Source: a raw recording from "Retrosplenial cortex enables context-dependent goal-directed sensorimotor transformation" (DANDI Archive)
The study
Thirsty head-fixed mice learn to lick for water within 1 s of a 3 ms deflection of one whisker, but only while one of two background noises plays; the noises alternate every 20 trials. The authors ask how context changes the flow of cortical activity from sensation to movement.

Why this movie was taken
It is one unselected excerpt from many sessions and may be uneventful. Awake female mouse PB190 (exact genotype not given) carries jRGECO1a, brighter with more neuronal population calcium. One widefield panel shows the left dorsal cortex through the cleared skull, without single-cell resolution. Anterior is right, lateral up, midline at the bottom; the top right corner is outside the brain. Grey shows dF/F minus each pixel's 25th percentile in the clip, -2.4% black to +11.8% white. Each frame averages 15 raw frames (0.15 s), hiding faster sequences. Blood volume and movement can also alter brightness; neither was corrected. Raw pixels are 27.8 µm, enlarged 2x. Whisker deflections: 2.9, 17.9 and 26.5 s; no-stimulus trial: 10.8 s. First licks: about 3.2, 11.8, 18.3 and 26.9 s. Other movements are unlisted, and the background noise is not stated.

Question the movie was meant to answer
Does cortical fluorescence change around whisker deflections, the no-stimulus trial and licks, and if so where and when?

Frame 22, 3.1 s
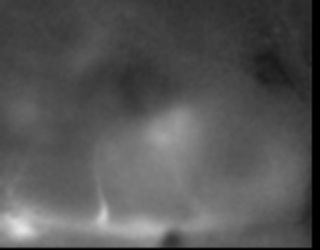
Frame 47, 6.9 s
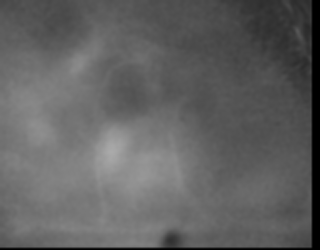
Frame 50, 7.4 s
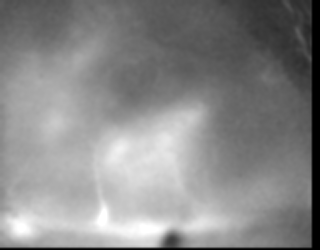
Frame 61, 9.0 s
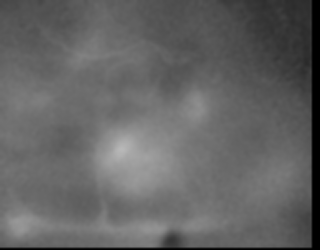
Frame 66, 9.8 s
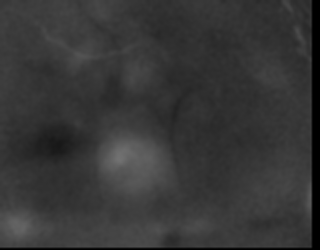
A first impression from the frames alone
Two licks are followed by a long mouth-cortex state and two by a short one, which may separate rewarded from unrewarded licking. Seen: after the 3.2 s lick the lateral mouth focus and midline streaks are still present at 4.2 s, and after the 18.3 s lick they are still present at 19.5 s. After the no-stimulus lick (11.8 s) the broad state and most streaks are gone by 12.4 s. After the 26.9 s lick they have largely collapsed by 27.2 s, leaving only a weak lateral territory. Inference: the long state is consummatory licking for delivered water and the short one is an unrewarded lick that the mouse abandons. The no-stimulus lick should earn nothing, which fits. The 26.9 s lick followed a touch, so its short state would suggest no water, for example because the context was unrewarded. Four licks cannot establish this, and bout length alone could explain it.

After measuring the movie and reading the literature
Long and short mouth-cortex responses after licks
In one 30-second clip from one mouse, mouth-related cortex stayed bright for about a second or more after two licks and faded in about half a second after two others; continued drinking after a water reward would explain it, but the clip does not say which licks were rewarded.

The tests that would settle this cannot be run here: the clip lacks reward times, context labels, full lick times and face video. The one available repeat was mixed. What follows concerns four licks of one mouse.

The observation holds. In 2 of 4 licks (3.2 and 18.3 s) the midline signal stays above 4% for 1.2 and 1.5 s; in 2 of 4 (11.8 and 26.9 s) for 0.45 s. A spot at the lateral edge of mouth cortex reaches 6.6-6.7% in the long pair against 1.2-3.2% in the short pair. At 0.6-0.9 s after the first lick it is still at 4-6% in the long pair and at baseline in the short pair. The pairs already differ in the first 0.45 s, and the main tongue/jaw peak is brief every time. Percentile subtraction, averaging and clipping should not create this split, but I chose the lateral region after seeing it. Midline streaks should not be read as mouth activity: they occur without listed licks and in a calcium-insensitive mouse, where the lateral spot is nearly absent at one lick.

A thirsty mouse that gets water keeps drinking; one that licks a dry spout stops. Only 1 of 4 licks has a reward status fixed by rule: the no-stimulus lick was unrewarded, and it was short. For the 26.9 s lick there is a clue. At 24.3-24.75 s auditory cortex alone rises to 5% with no listed event, and the source paper reports such activation when the background noise switches. A switch would make the next touch the first of a new, perhaps unrewarded, block.

Several measurements weaken this. In the other calcium mouse, 3 of 3 water licks show the lateral spot, but at most 1 of 3 shows long persistence, and in both whisker trials the spot was present before the listed first lick, so water did not start it. Lateral peaks up to 4.7% occur without listed licks. A similar auditory patch occurs in a clip with no known switch, and no retrosplenial rise accompanies it here.

I still favour drinking against abandoned licking, at about 60%; lick number, vigour or a missed drop remain possible.

The idea is not new. A home-cage imaging study reports that unrewarded no-go licks start with a motor response but lack the later high-rate licking and frontal activity. The source-paper passages I read contain no post-lick comparison. What is left is a lateral spot that outlasts the tongue/jaw peak in two licks, and a block label to check near 24.4 s.

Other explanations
1. Licking or movement vigour varies for reasons other than water (about 20%). For: the short unlisted 21.9 s event, long midline brightening at 7.2 s without a listed lick, lateral peaks up to 4.7% without listed licks, and variable persistence after known water. Against: the split fits a plausible reward history. Lick times would decide.
2. All three touches were rewarded and the mouse missed or ignored the 26.9 s drop (about 15%). For: no labels; block changes come once in 20 trials. Against: the auditory event just before.
3. Blood volume, movement artefact or stray light (about 3% for the lateral focus; likely a contributor to the midline streaks). For: midline and vessel brightening in tdTomato (1 of 1 lick). Against for the focus: 0.6% in that lick, no measurable shift. The control is another mouse.
4. A stimulus-driven against spontaneous lick difference (about 2%). Against: 26.9 s followed a touch but resembles the no-stimulus lick.
5. A reward-value signal independent of movement: no evidence, not excluded by any test here.

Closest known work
Nearest, opened: PMC7332290, head-fixed mouse mesoscale GCaMP. On unrewarded no-go licks there was an initial limb and motor response, but mice failed to show high lick rates and associated frontal motor activity later, as no reward was given. Same: short against sustained licking-related cortex by reward. Differs: averages, delayed go/no-go task, frontal cortex rather than a lateral spot. LEFT AS NEW: only a lateral spot that outlasts the tongue/jaw S1 peak in 2 of 4 licks, with unlabelled reward.
PMC3622888 (opened in passages): rat medial prefrontal reward activity driven by consummatory licking; different species, area and method.
PMC6859494 (opened in passages): tongue-jaw motor cortex encodes lick direction, with unrewarded catch trials; no long/short comparison found.
PMC8285666 (opened in passages): widefield delayed-lick task; early licks against hits, not post-reward duration.
PMC13313688 (source, opened in passages): auditory activation at context change; no post-lick outcome comparison found.
PMC6131144 (not opened; listing only): rat oral somatosensory cortex responds to oral stimuli and movements; a lead.

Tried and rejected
Midline streaks as a mouth marker: rejected, present without listed licks and in tdTomato. Duration as the only difference: rejected, amplitude and early map differ. Lateral/midline ratio as a divider: rejected, overlap at 21.9 s (0.57) and in the PB176 tone trial (0.31). Lateral focus as a response to water itself: disfavoured, it starts before the first lick in PB176. Long persistence after every known water lick: not reproduced, at most 1 of 3. Auditory patch as a unique noise-change signature: weakened by PB176. Retrosplenial rise at 24.4 s: not found. Motion, duplicates, saturation: too small. Searches 20-23, 26-27 and 32-34 found no report of this exact lateral contrast; a limited search.

